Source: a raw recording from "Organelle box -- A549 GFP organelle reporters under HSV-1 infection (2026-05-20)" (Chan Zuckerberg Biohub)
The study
A collection of live A549 human lung adenocarcinoma cells, each well carrying one of eight GFP-tagged organelle markers, either uninfected or given mCherry-tagged herpes simplex virus 1 (HSV-1) at MOI 3, to record organelles and cell state over time.

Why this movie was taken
It is one of 14 infected fields with the early endosome marker EEA1; 9 uninfected fields (well D4) are the control. Fields of one well may overlap and are not independent replicates. Top left: EEA1-GFP, a maximum projection that may not span the full cell depth. Top right: label-free phase, reconstructed from brightfield, one plane. Bottom left: the virus's mCherry, which fills infected cells, one plane. Bottom right: Hoechst (DNA), one plane. Spinning-disk confocal, 0.349 µm per pixel; 8 frames at 0, 3, 6, 9, 12, 15, 18 and 21 h after virus addition. Frames listed as 4 and 5 are black because no cells were in focus (whether counting starts at 0 or 1 is not stated). Contrast is fixed, gamma 0.7, and bright parts can saturate; bleaching, drift and focus are uncorrected. Cells may move, divide or detach unseen between frames.

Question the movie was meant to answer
Do EEA1-GFP distribution, cell shape, viral mCherry and nuclear DNA staining change over 21 h after virus addition, and if so when and in which cells?

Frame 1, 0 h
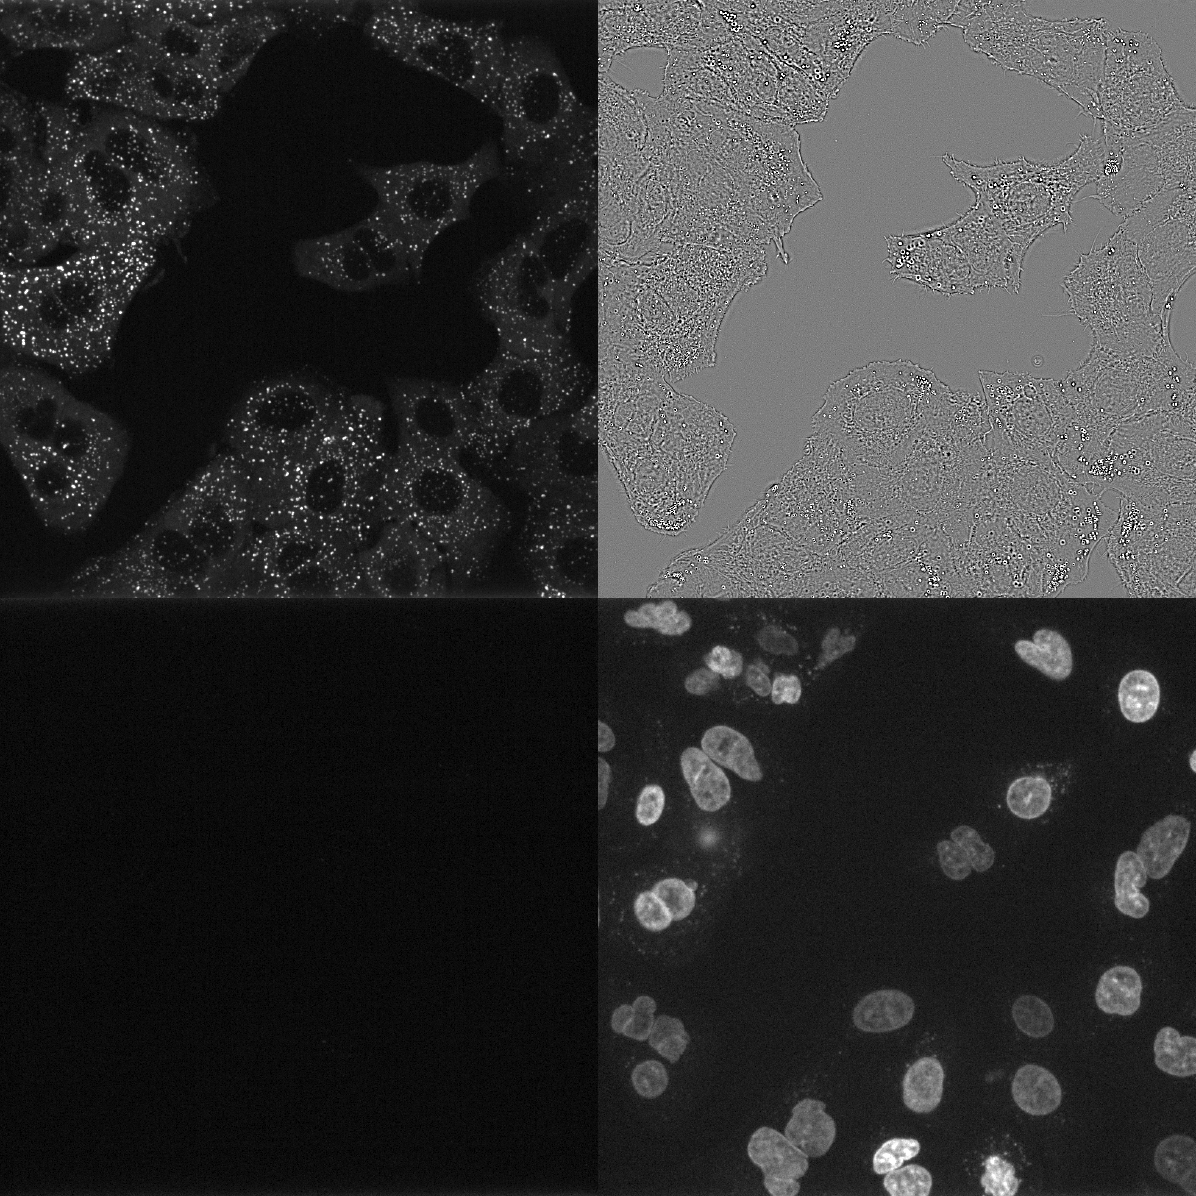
These A549 lung epithelial cells sort what they take in through early endosomes. There, EEA1 binds Rab5 and the lipid PI3P and tethers incoming vesicles so that they fuse; cargo is then recycled or sent on to lysosomes. In other work, HSV-1 enters by fusing at the plasma membrane or after uptake, depending on cell type. Its capsid then travels along microtubules to the nucleus, where viral genes are expressed and DNA is replicated. The experiment asks whether infection rearranges this endosomal system as nuclei and cell shape change.

At virus addition the cells look healthy: they lie flat in cohesive islands, with thin, sometimes spiky margins facing open substrate. EEA1-GFP marks many separate puncta dispersed through the cytoplasm over a diffuse, probably cytosolic pool, leaving the nuclei dark. Brightness differs between neighbours, probably through reporter expression, so each cell is best compared with itself. Most nuclei show smooth outlines and textured chromatin, but several are lobed or clustered before any viral effect could develop, so that shape alone cannot signal infection. No cell shows viral mCherry, as expected before viral gene expression; this cannot reveal which cells have bound or taken up virus.

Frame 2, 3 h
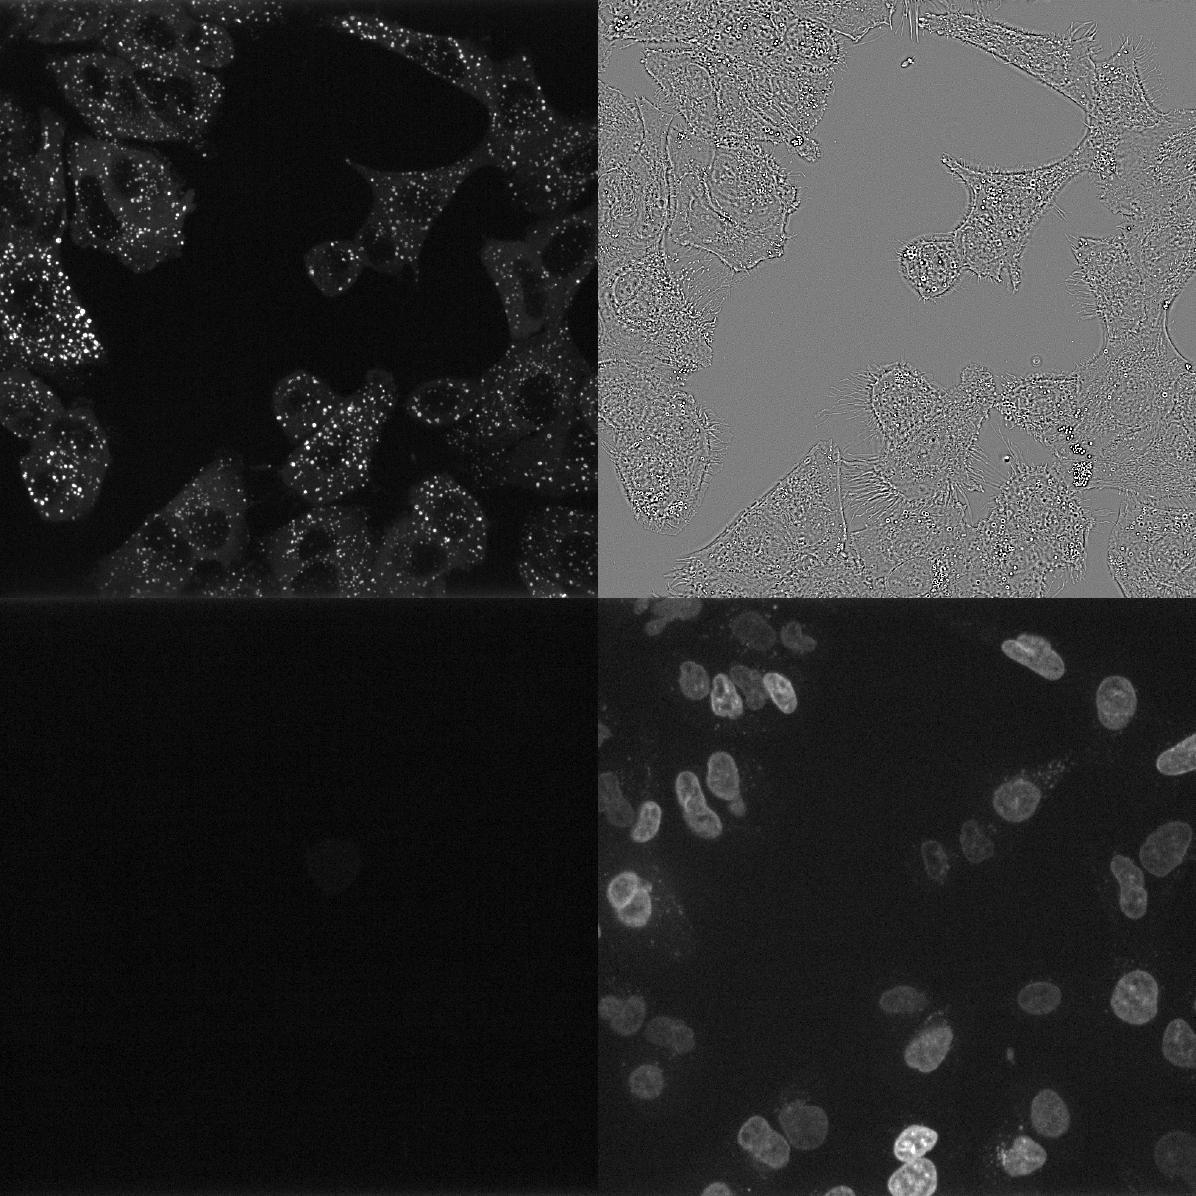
The epithelial islands are loosening: cells pull in their edges and separate from neighbours, leaving fine retraction fibres where adhesions probably still hold the substrate while the cell cortex contracts. Gaps open in the lower island and along the left one, and the area the cells cover falls by about a sixth. Cells in two other fields of the infected well shrink alike, whereas three uninfected fields hold their area to within a few per cent. Virus exposure is therefore the likelier cause than imaging stress, even in cells without detectable mCherry; a difference between the two wells, such as handling at inoculation, remains possible.

One cell, the lower partner of the isolated pair, has rounded up and shows faint, cell-wide mCherry, probably the first viral reporter expression. Its thickness may help reveal the signal. The nuclear cluster there has separated into two bodies, only one within the rounded cell.

EEA1 remains punctate, so early endosomes persist. They look coarser and brighter in several contracted cells. Across the field puncta are no denser per cell area than before, so packing into a smaller footprint is not the whole story; endosome fusion is a possible contributor. Many nuclei are narrower or dimmer, but uninfected nuclei also dim over these hours, so part of that loss is not viral.

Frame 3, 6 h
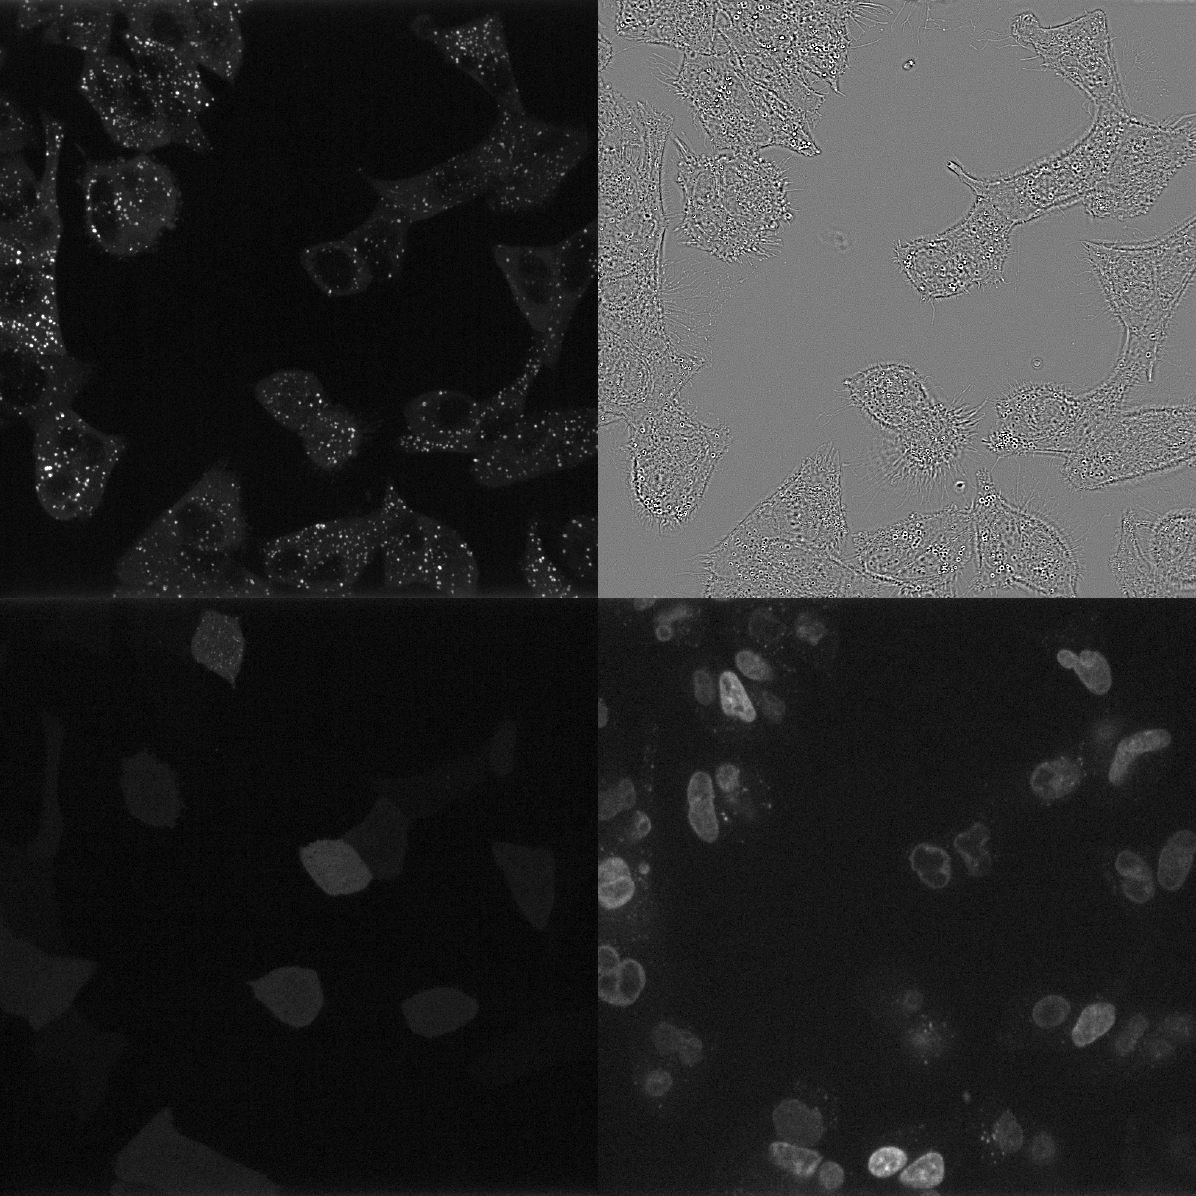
Viral gene expression has spread from one cell to many. mCherry now fills about seventeen cells at very different levels, brightest in the cell that lit first; several are only just above background. That first cell has regained a broad contact with its neighbour and slightly enlarged its footprint while brightening more than tenfold, so thickness alone did not create its signal, and its rounding was reversible.

Its nucleus has lost the even Hoechst texture and become a rim around a dark interior. Its faintly mCherry-positive neighbour and a cell at the left edge show similar rims, and the next cell in the row has a dark hollow in its nucleus. In other work, HSV-1 replication compartments expand and push host chromatin against the envelope from about 4 to 8 h, depending on cell type (PMC6832731), which probably explains this pattern. Blurred nuclei elsewhere may simply be out of focus.

The islands keep fragmenting into compact or narrow, bridge-linked cells, including some without detectable mCherry, so retraction does not by itself mark cells expressing the reporter. Uninfected islands spread slightly over the same hours.

EEA1-positive endosomes persist but fewer are bright enough to resolve, about 36 per 1000 µm² of cell against 45 at 3 h. Puncta look sparse or dim in several mCherry-positive cells, while lower mCherry-negative cells keep many. Uninfected cells keep their density, so bleaching alone does not explain the loss; EEA1 leaving membranes, fewer endosomes or falling reporter supply remain possible.

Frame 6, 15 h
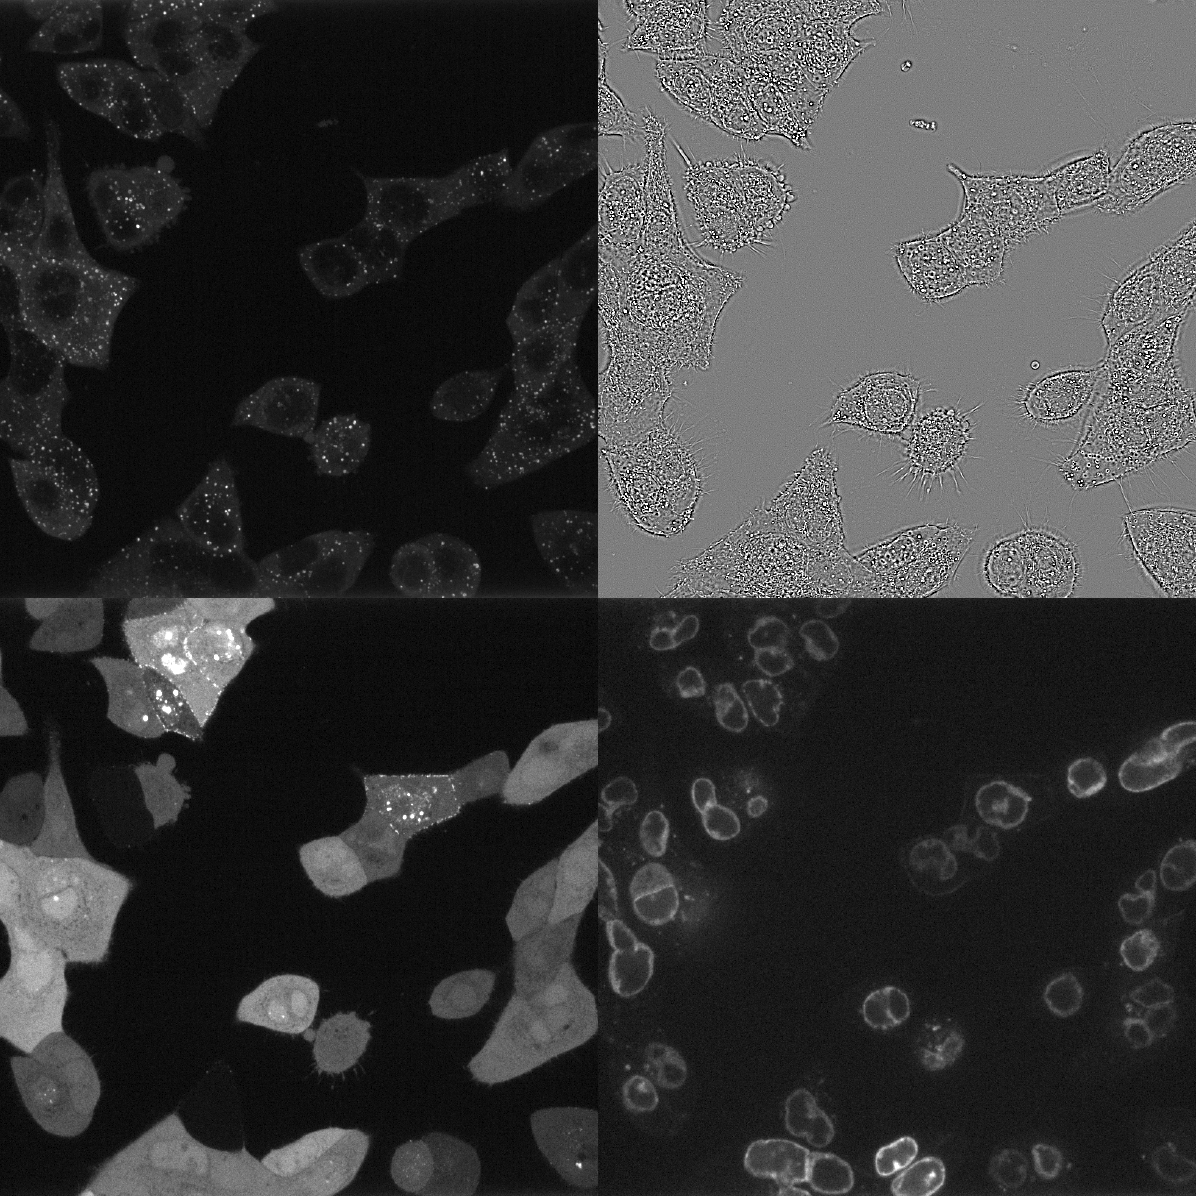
Infection has reached every cell examined: mCherry now fills almost the whole field, including lower cells that were negative at 6 h, so lack of signal then did not mean uninfected. Two cells, one at the left and one at the bottom, show only a trace above background. The 9 h gap hides when each cell turned on.

Most nuclei now show Hoechst rims around darker interiors, some with bright inner clumps, consistent with replication compartments displacing host chromatin; uninfected nuclei stay filled at this time. Even the two mCherry-poor cells have rims, so reporter level is an imperfect measure of infection. A few cells carry intense mCherry bodies in or around nuclei and puncta along borders, possibly viral assemblies and particles reaching junctions, or reporter aggregates.

EEA1 puncta persist but fall to about 27 per 1000 µm² of cell, roughly half the density in uninfected cells, whose puncta have not declined. This argues for an effect of infection over bleaching. The loss is uneven: both mCherry-poor cells keep many bright puncta and the central and bottom groups few, yet a bright left cell still has many. Host shutoff, which degrades host mRNA in other work (PMC7925104), or endosome remodelling could contribute.

Most cells remain attached, compact and fringed with fibres. Against the left mCherry-poor cell, an mCherry-positive neighbour has lost about a third of its area since 6 h and is blebbing. A cell at the upper right is gone from its place; it may have detached or drawn in beside its neighbour, where two nuclei now lie together.

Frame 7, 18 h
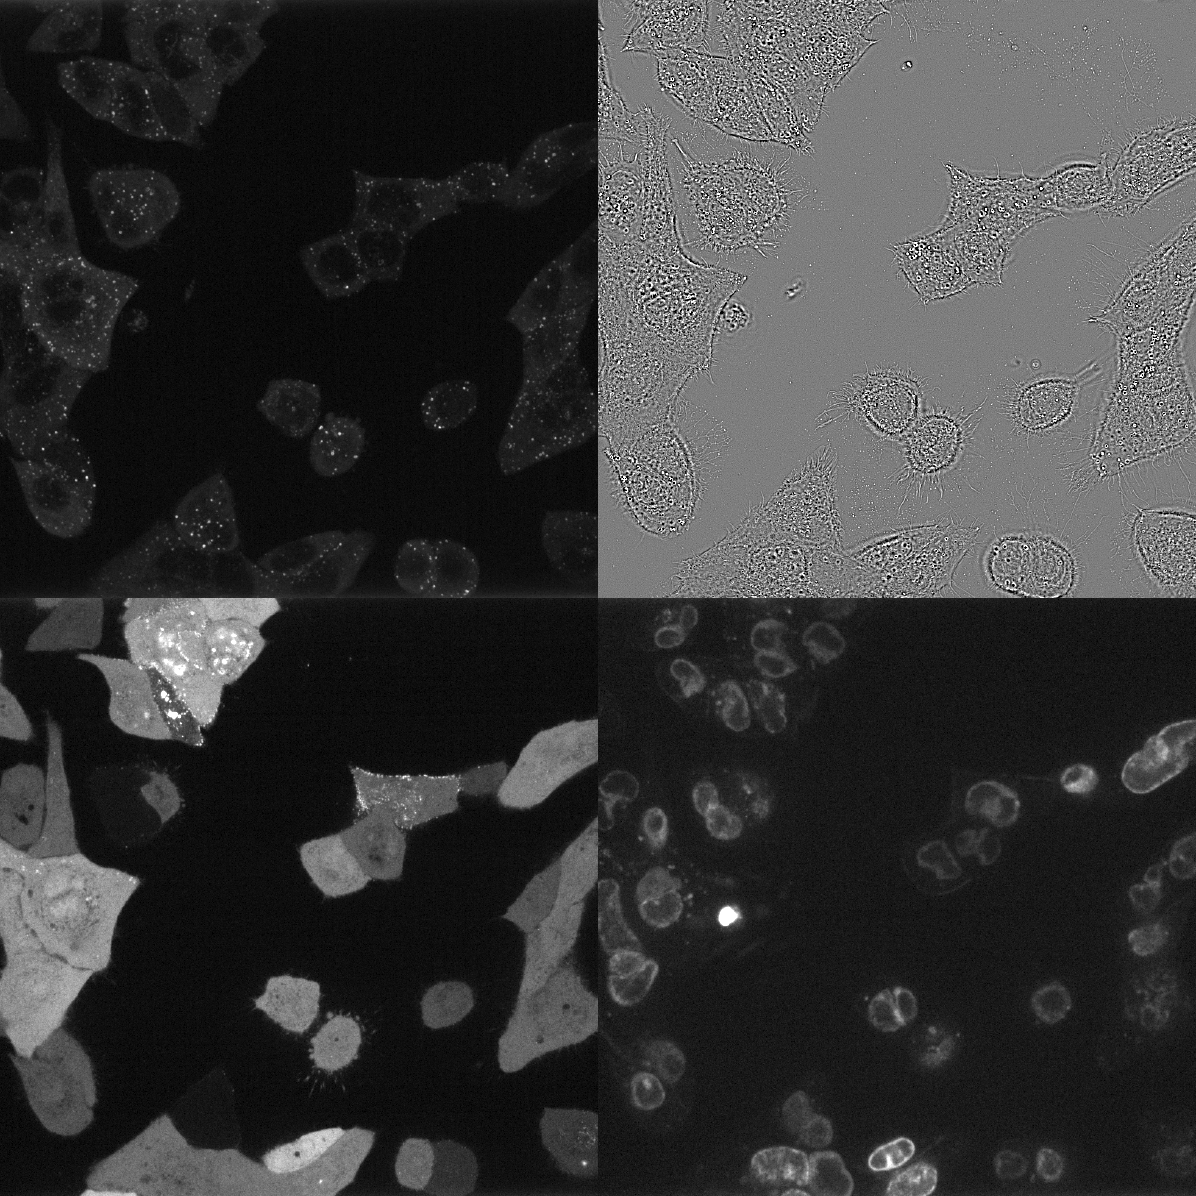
Infection has moved into a later stage, with mCherry being redistributed inside cells that already expressed it. In the bridge-linked central cell, the large bodies around the nucleus give way to many finer puncta in the cytoplasm, while the row along its edges, already present at 15 h, persists and thickens at one free side. This could be assembled particles moving outward, as in HSV-1 egress elsewhere, or reporter aggregates breaking up. In the detached pair between the islands, the upper cell contracts and its nuclei no longer stand out in mCherry, through leakage across the envelope or a shifted focal plane.

Nuclear rims persist, many blurrier and with less empty interiors. The small cell bridging the central group to its upper-right neighbour goes further: its rimmed nucleus has shrunk by about a fifth and largely filled with bright Hoechst signal, suggesting chromatin condensation, though a change of plane could contribute. The lower end of the right island draws in, leaving fibres, and fine remnants dot the substrate, yet most cells stay attached. The blebbing cell beside the left mCherry-poor cell has lost more area, down to about 190 µm². A compact, intensely Hoechst-stained body beside the left island is probably a dead cell or fragment; its origin was not seen.

EEA1 puncta fall further, to about 22 per 1000 µm², while the two mCherry-poor cells retain clear ones. Uninfected cells keep nearly 60, so bleaching is an unlikely main cause; reporter loss and EEA1 release remain unresolved.

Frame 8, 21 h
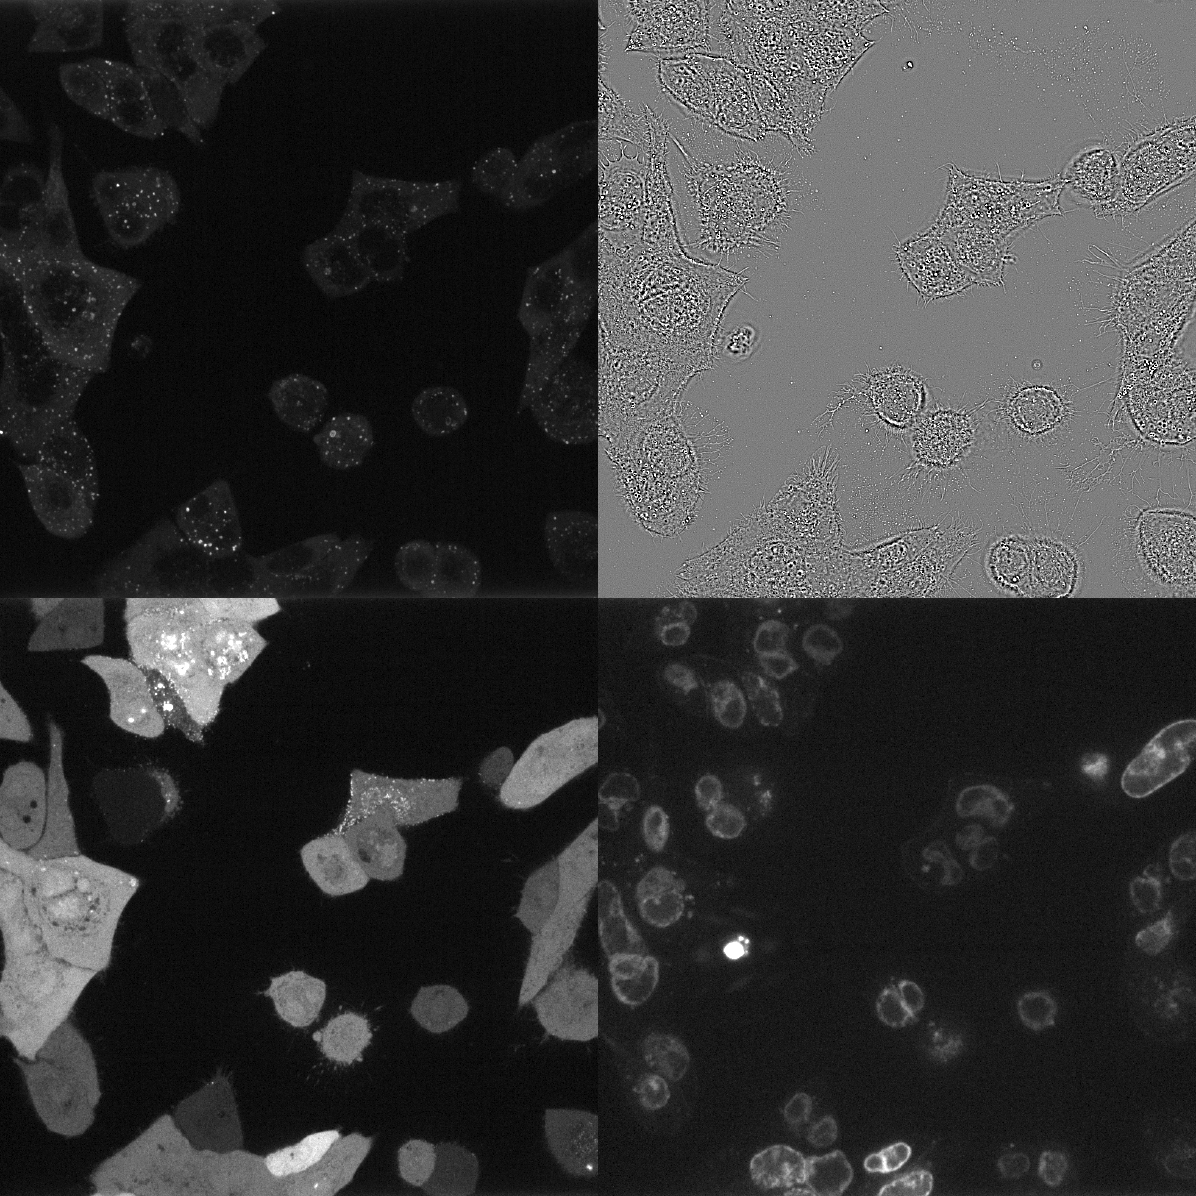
Late infection goes on with more retraction and signs of death in individual cells, but little visible loss of cells. The lowest cell of the right island pulls in and rounds, leaving fibres on its former footprint. The small cell linked to the central group also rounds, and its bridge thins to a narrow contact. Weakening adhesion under continued cortical tension probably explains both. That small cell's nucleus is now a compact bright body without a clear rim, which fits a dying, condensing nucleus, although rounding has also changed its plane.

The mCherry-poor bottom cell now fills with a weak signal, so its reporter was delayed rather than absent; the left one also rises a little from its trace level. The infected neighbour beside that left cell is reduced to a punctate crescent of about 130 µm², with patchy Hoechst. In the central cell, mCherry puncta gather near the nucleus and at the side facing its neighbours, while an edge row remains, so net outward movement is not established. The upper cell of the detached pair shows faint nuclear mCherry again, which favours a focal shift over leakage at 18 h. Hoechst rims persist in many nuclei, while the dense body now has small beads beside it, supporting a dying, fragmenting cell.

EEA1 puncta dim in the solitary rounded cell and fall to about 19 per 1000 µm² across the field, while both mCherry-poor cells keep roughly twice that. Endosomes therefore last to 21 h. Uninfected cells hold about 60, so infection, more than bleaching, probably drives the loss.

